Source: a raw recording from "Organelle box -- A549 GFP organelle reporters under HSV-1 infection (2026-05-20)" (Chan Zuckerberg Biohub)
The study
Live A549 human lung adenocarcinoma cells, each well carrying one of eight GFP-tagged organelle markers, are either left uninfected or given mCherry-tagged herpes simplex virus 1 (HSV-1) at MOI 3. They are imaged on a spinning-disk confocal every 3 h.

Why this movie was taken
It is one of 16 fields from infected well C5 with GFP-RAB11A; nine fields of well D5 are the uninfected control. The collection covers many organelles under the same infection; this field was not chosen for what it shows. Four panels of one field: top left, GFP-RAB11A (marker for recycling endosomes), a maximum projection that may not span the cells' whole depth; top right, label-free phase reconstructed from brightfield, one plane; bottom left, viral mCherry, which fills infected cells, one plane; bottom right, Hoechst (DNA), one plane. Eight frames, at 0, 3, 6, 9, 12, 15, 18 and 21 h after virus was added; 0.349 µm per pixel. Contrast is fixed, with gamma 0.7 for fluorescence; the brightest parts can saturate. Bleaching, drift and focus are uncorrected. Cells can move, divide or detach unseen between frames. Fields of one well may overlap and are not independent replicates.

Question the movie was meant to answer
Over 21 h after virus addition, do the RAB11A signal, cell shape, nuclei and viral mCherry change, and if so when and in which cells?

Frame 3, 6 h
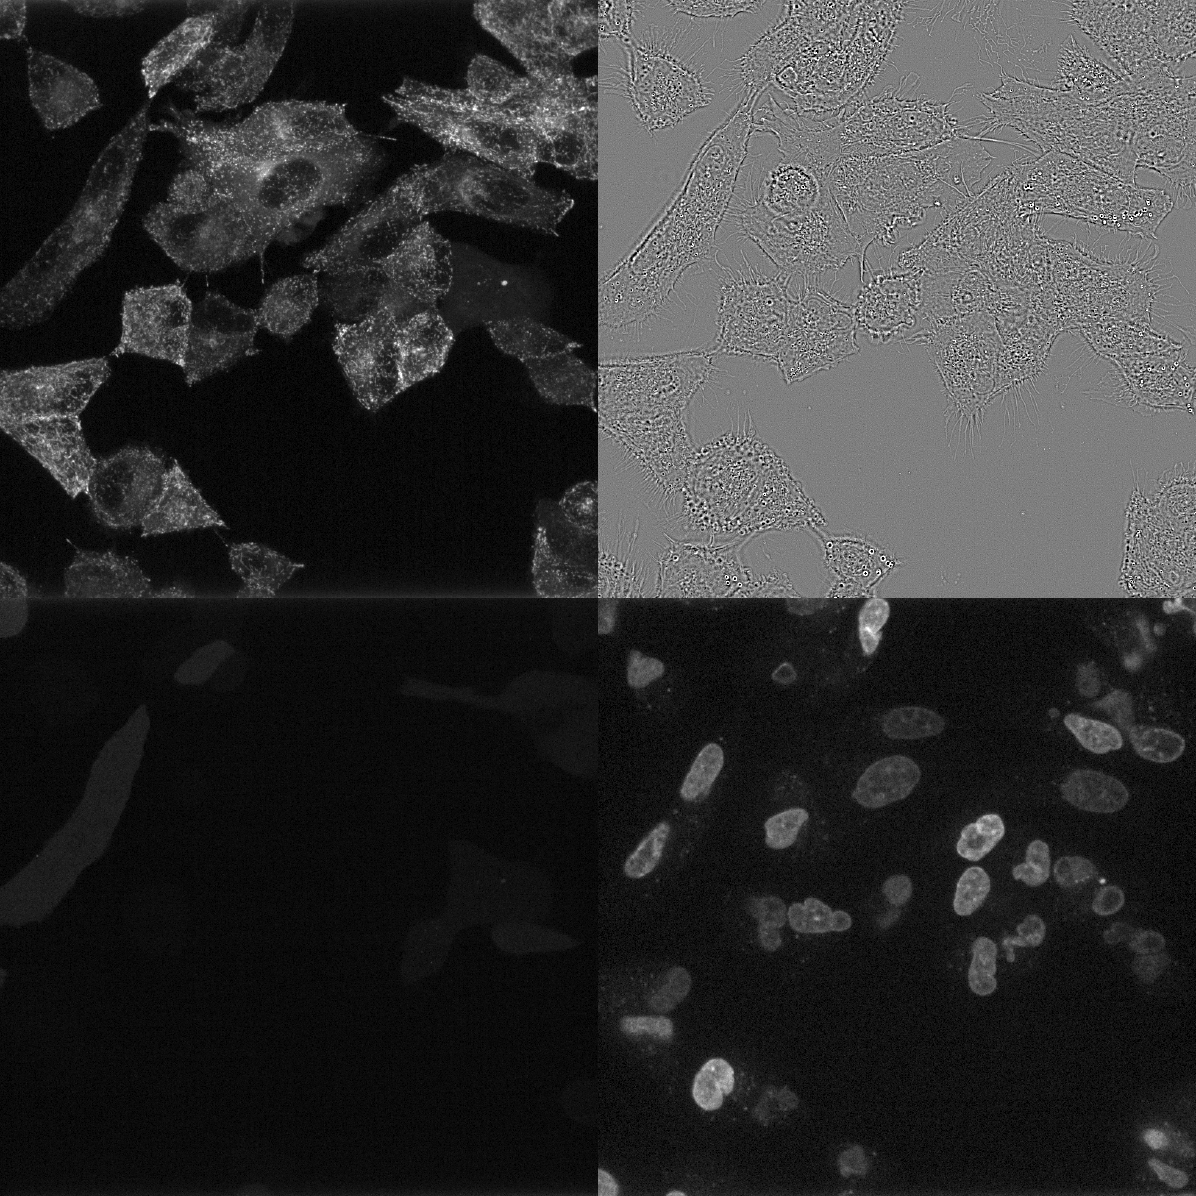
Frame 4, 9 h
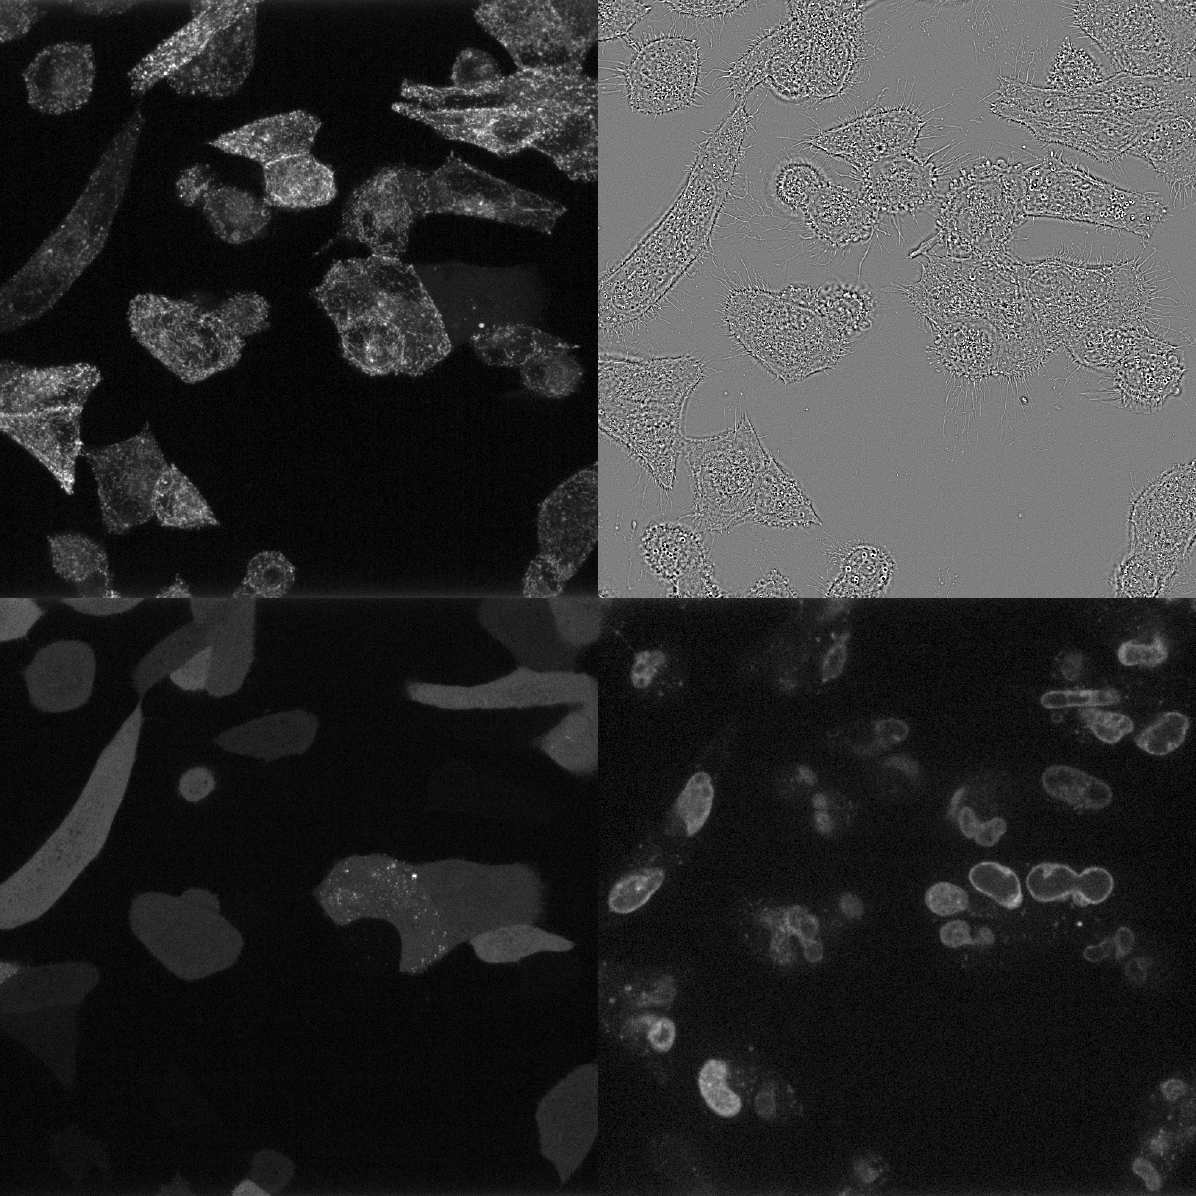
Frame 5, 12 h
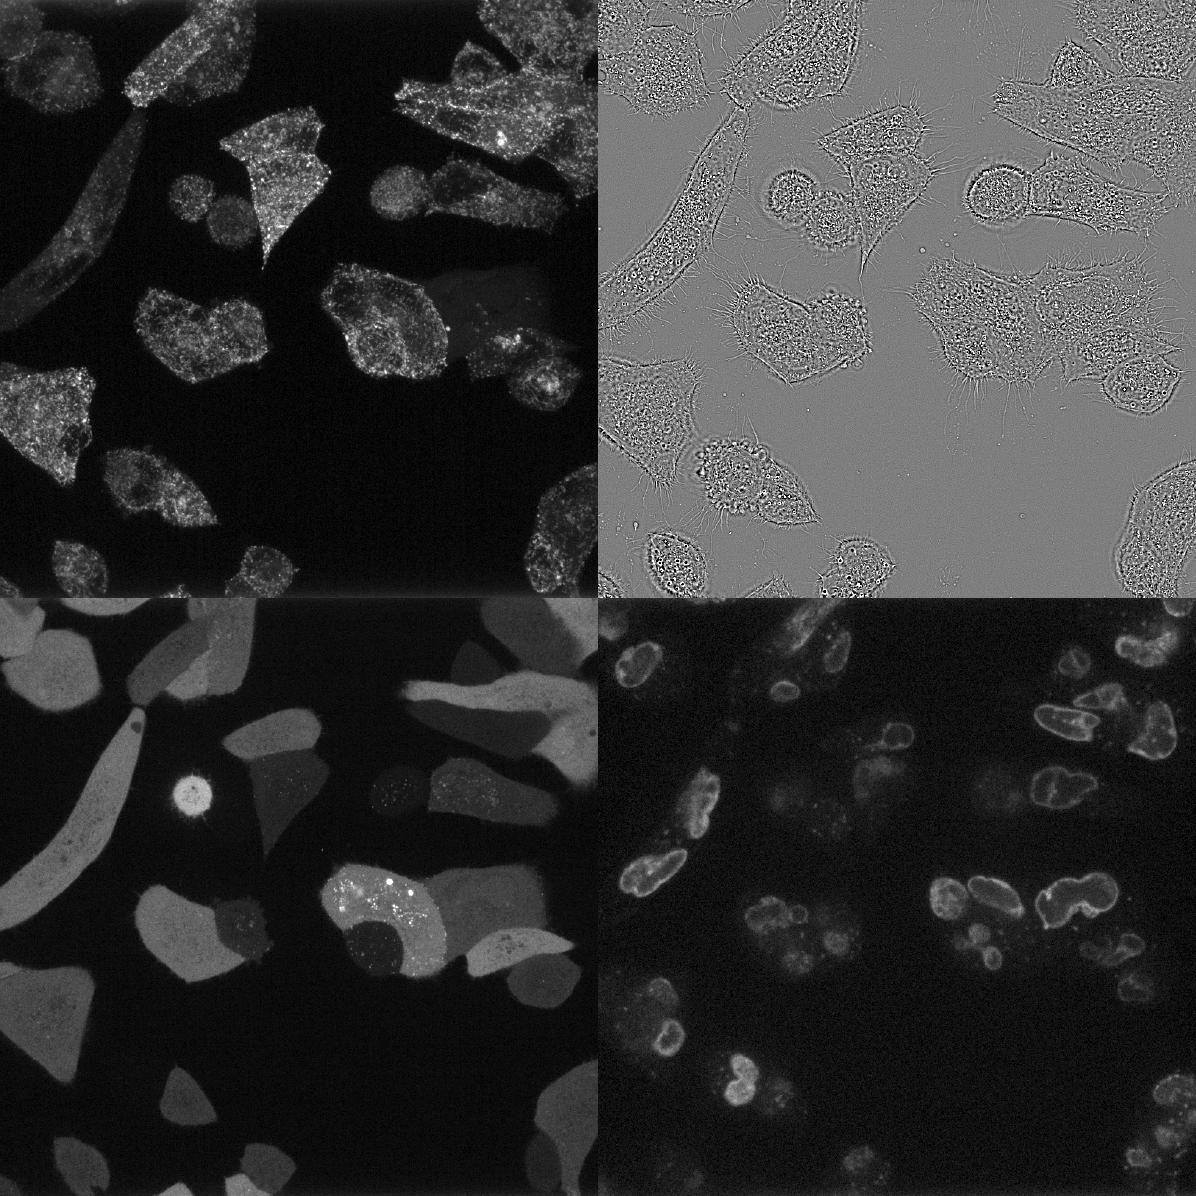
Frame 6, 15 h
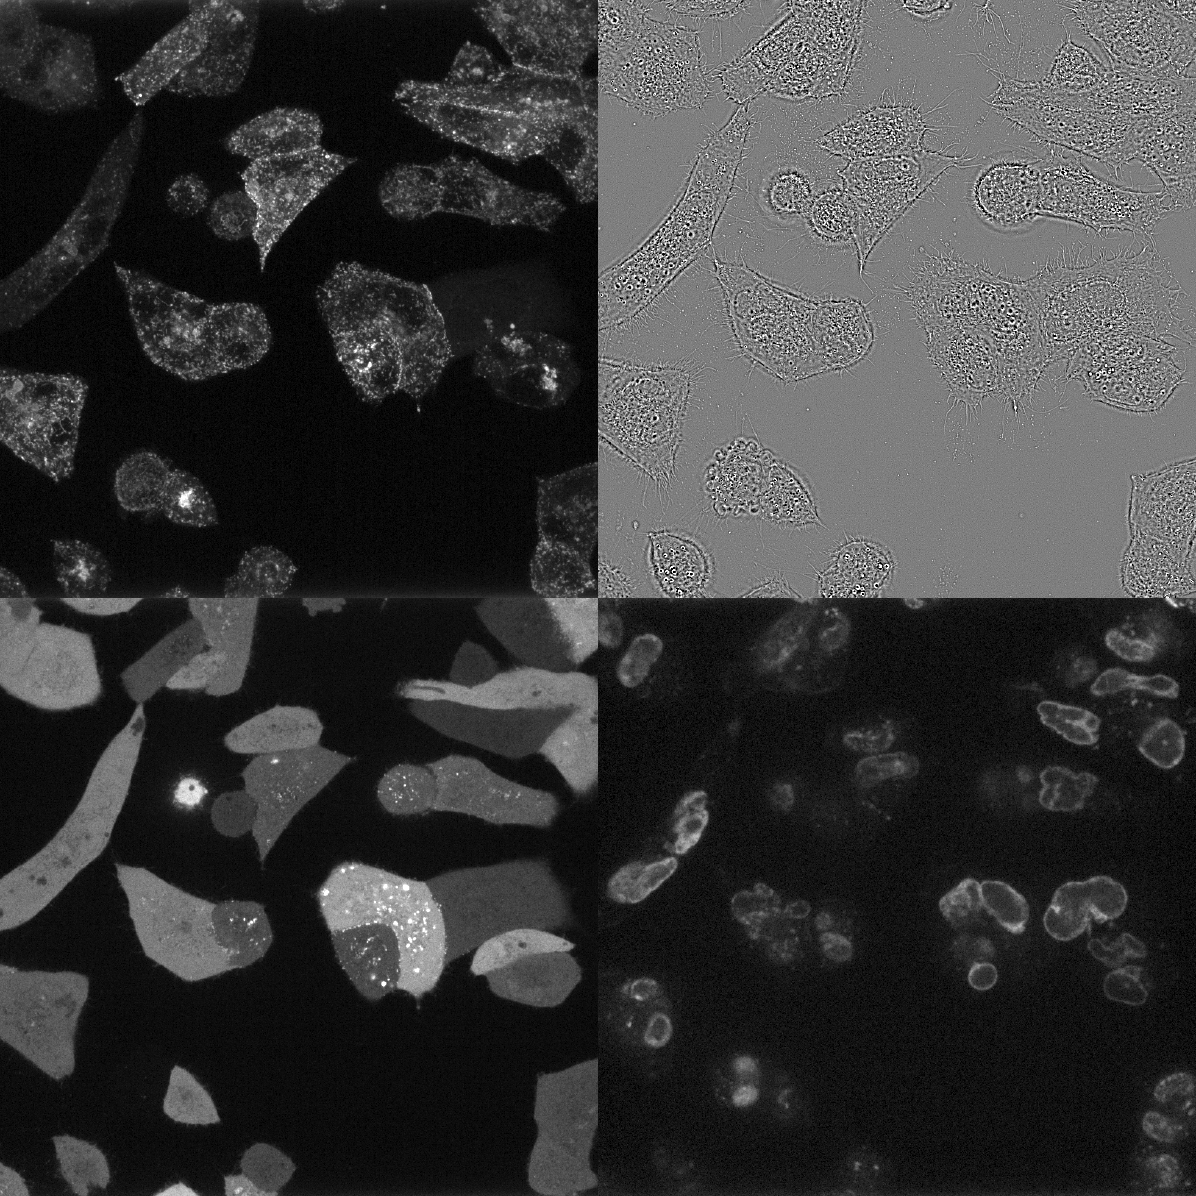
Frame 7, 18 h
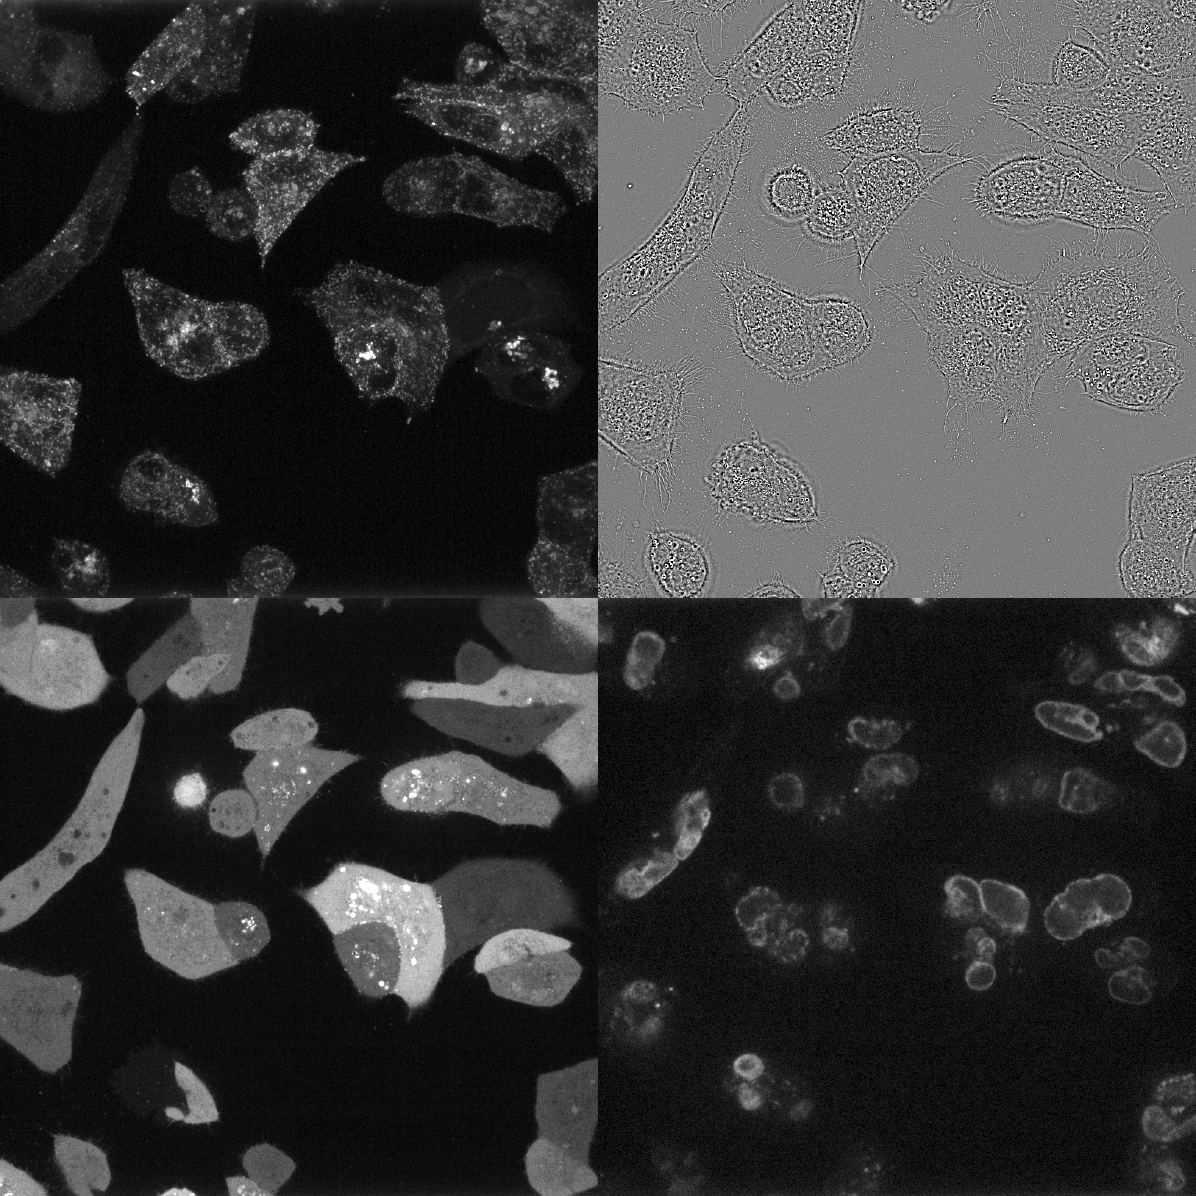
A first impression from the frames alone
MCherry bodies form in late or dim cells and are nearly absent from several early or brighter ones. Seen: the spindle cell is positive at 6 h and stays bright but gains few puncta by 21 h, as do the far upper-left and left-central cells. The nested cell, the small companion of the left-central cell and the rounded cell of the right-hand pair carry puncta at 12-15 h, while their diffuse signal is still low. The central cell has both bright diffuse signal and puncta. Inference: body formation is not a simple concentration threshold for the reporter. It may depend on stage, on which tagged product is made, on a host state, or on a different source such as uptake or transfer from a neighbour. This contrast between cells is not explained in the notes. The elongated bright cell at upper right gains some puncta late, so the split is not absolute.

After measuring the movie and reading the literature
Viral reporter clumps in some infected cells only
In one well of lung cells infected with a red-tagged herpes virus, about a quarter of the cells measured (27 of 108) held bright red bodies at 15 h, and neither how red a cell was nor when it turned red told which cells would have them.

What the bodies are cannot be tested here: there is no z-stack, no lysosome or capsid marker, and the tagged product is not named. What can be tested is which cells have them.

In this field some infected A549 cells carry bright mCherry bodies while others, as red or redder, do not. The first reader named the rich cells correctly (6 of 6) and the poor ones mostly (2 of 3; the left-central cell is weakly positive). Synthetic spots are recovered in bright and dim cells alike, so display contrast does not explain the split.

"Late or dim" fails as a rule. The richest cell of the movie is bright and punctate at 9 h, five dim cells have none, and in C5_13 a cell already faintly positive at 3 h is packed at 6 h. Across four fields of one well, 27 of 108 cells are rich: 7/25, 8/38, 10/38 and 2/7 by onset at 6, 9, 12 and 15 h (p=0.94), and 11/36, 9/36, 7/36 from dimmest to brightest third (p=0.33). An uncorrected absolute count rises weakly with brightness and earlier onset, the reverse of the title. Of 36 early, bright, poor cells that could be followed, 35 stayed poor. The reader's inference that no simple threshold governs body formation is therefore supported; dependence on onset is not.

The best fit, at slightly under even odds, is that a minority of cells delivers newly made reporter to endo-lysosomal or autophagic compartments, where mCherry is known to survive. Bodies are absent at 0 and 3 h. In one well-tracked cell they begin near the edge and lie deeper and larger later, but in others they are central from the start. In 3 of 7 early cells the brightest spot outshines every diffuse cell in view; in 4 it does not.

Uptake from neighbours thus stays possible, mainly for later cells: cell-free specks are 0-1 per field to 12 h and then rise, and membrane remnants on the glass gained specks. Rich cells may adjoin one another, but this depends on the definition (p 0.008 to 0.37). Assembly of a tagged virion protein is the other main rival; aggregates of tagged VP26 vary by cell type and stage (PMC3432071).

The mCherry panel is a single plane, not a projection, so bodies outside it could be missed; gamma was undone, and saturation limits late counts in the central cell. The uninfected field was empty.

No source paper exists. What remains new is a count of a split between cells in one well. LAMP1 or EEA1 wells and z-stacks would decide.

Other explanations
1. Uptake or transfer from neighbours or debris, about 20%.
- For: cell-free specks appear late (C5_0: 0 to 12 h, then 23 and 22; others 0-4 at 15 h, up to 11 by 21 h); one patch of membrane remnants on glass gained specks between 12 and 15 h; a small C5_13 cell has spots at 12 h while nearly dark; 4 of 7 early cells have spots no brighter than the field's brightest cytosol.
- Against: cell-free specks are 0-1 per field through 12 h; 3 of 7 early cells have spots above any diffuse level in view.
- Adjacency of rich cells is not robust: after removing split cells, 9 pairs vs 4.6 expected (p=0.027) under one definition, but p=0.008, 0.19, 0.37 and 0.20 under four others.

2. Tagged virion or tegument/capsid product (assemblies, aggregates), about 25%.
- For: tagged VP26 aggregates vary with cell type and stage (PMC3432071); in-nucleus share is often above nuclear area, e.g. 13/18 with area 0.38 and 10/11 with 0.43, but 8/24 with 0.31 and 1/5 with 0.32 in others.
- Against: 35/36 early bright poor cells stay spot-poor to the last frame; smooth whole-cell fill suggests a soluble reporter.

3. Mixed virus stock or genome variants, about 5%. Fits a split unrelated to onset; untestable here.

4. Single-plane sampling, about 5% as sole cause. Poor cells have sharp vacuoles in plane by eye and stayed poor over repeated frames, but bodies above or below the plane cannot be excluded.

5. A simple threshold on diffuse level or time since onset as a sufficient rule: disfavoured (27/108 rich, spread over all tertiles and onsets). Onset is known only to 3 h, from 15 h masks.

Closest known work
Nearest opened: PMC3432071 (passages): fluorescently tagged HSV-1 VP26 forms aggregates depending on tag, cell type and stage. Same: variable bodies of a viral reporter. Differs: known capsid tag, nuclear aggregates; here the reporter fills cells and bodies lie both inside and outside nuclei.

PMC3931630 (opened, passages): mCherry keeps fluorescing in lysosomes. Differs: lysosomal fusions, no virus, no split between cells.

PMC7948757 (opened, passages): ICP0/gC-mCherry timestamp virus; asynchronous single cells, mCherry localisation follows stage. Differs: glycoprotein fusion; here bodies do not follow onset.

PMC10374626 (opened, passages): single-cell state predicts HSV-1 infection, and infection alters neighbours. Same: host state and neighbours matter. Differs: no reporter bodies in the passages read.

PMC12716837 (abstract only): gM-mCherry/VP26 virus; structural tags.

Left as new: only the count that a whole-cell mCherry HSV-1 reporter forms bodies in 27/108 cells, unrelated to onset or diffuse level, in one well.

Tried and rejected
- Unseeded watershed over-split cells; replaced by hand-seeded regions checked on an overlay. Three regions (split, edge-contaminated or two-cell) were later removed.
- A low threshold (35 units) counted noise in bright cells; replaced by 80 units with dark-excursion counts and synthetic spots.
- Bleed-through, autofluorescence, visible inoculum: not supported.
- Clustering of rich cells: first p=0.026, but depends on definition (p 0.008-0.37); withdrawn as a firm claim.
- My earlier statement that the earliest spots outshine any diffuse neighbour: measured, true in 3 of 7; narrowed.
- Cell area p=0.045 unadjusted, GFP level p=0.53: not pursued.
- Nuclear location: inconclusive, Hoechst split within a cell is crude.
- Some per-frame contours of touching cells failed (rounded cell 18-21 h, C5_0 cell 26 at 12 and 18 h) and were not used.
- A first robustness script failed on a typing error and was rerun.
- Not possible here: z-stacks, capsid or lysosome marker, identity of the tag.

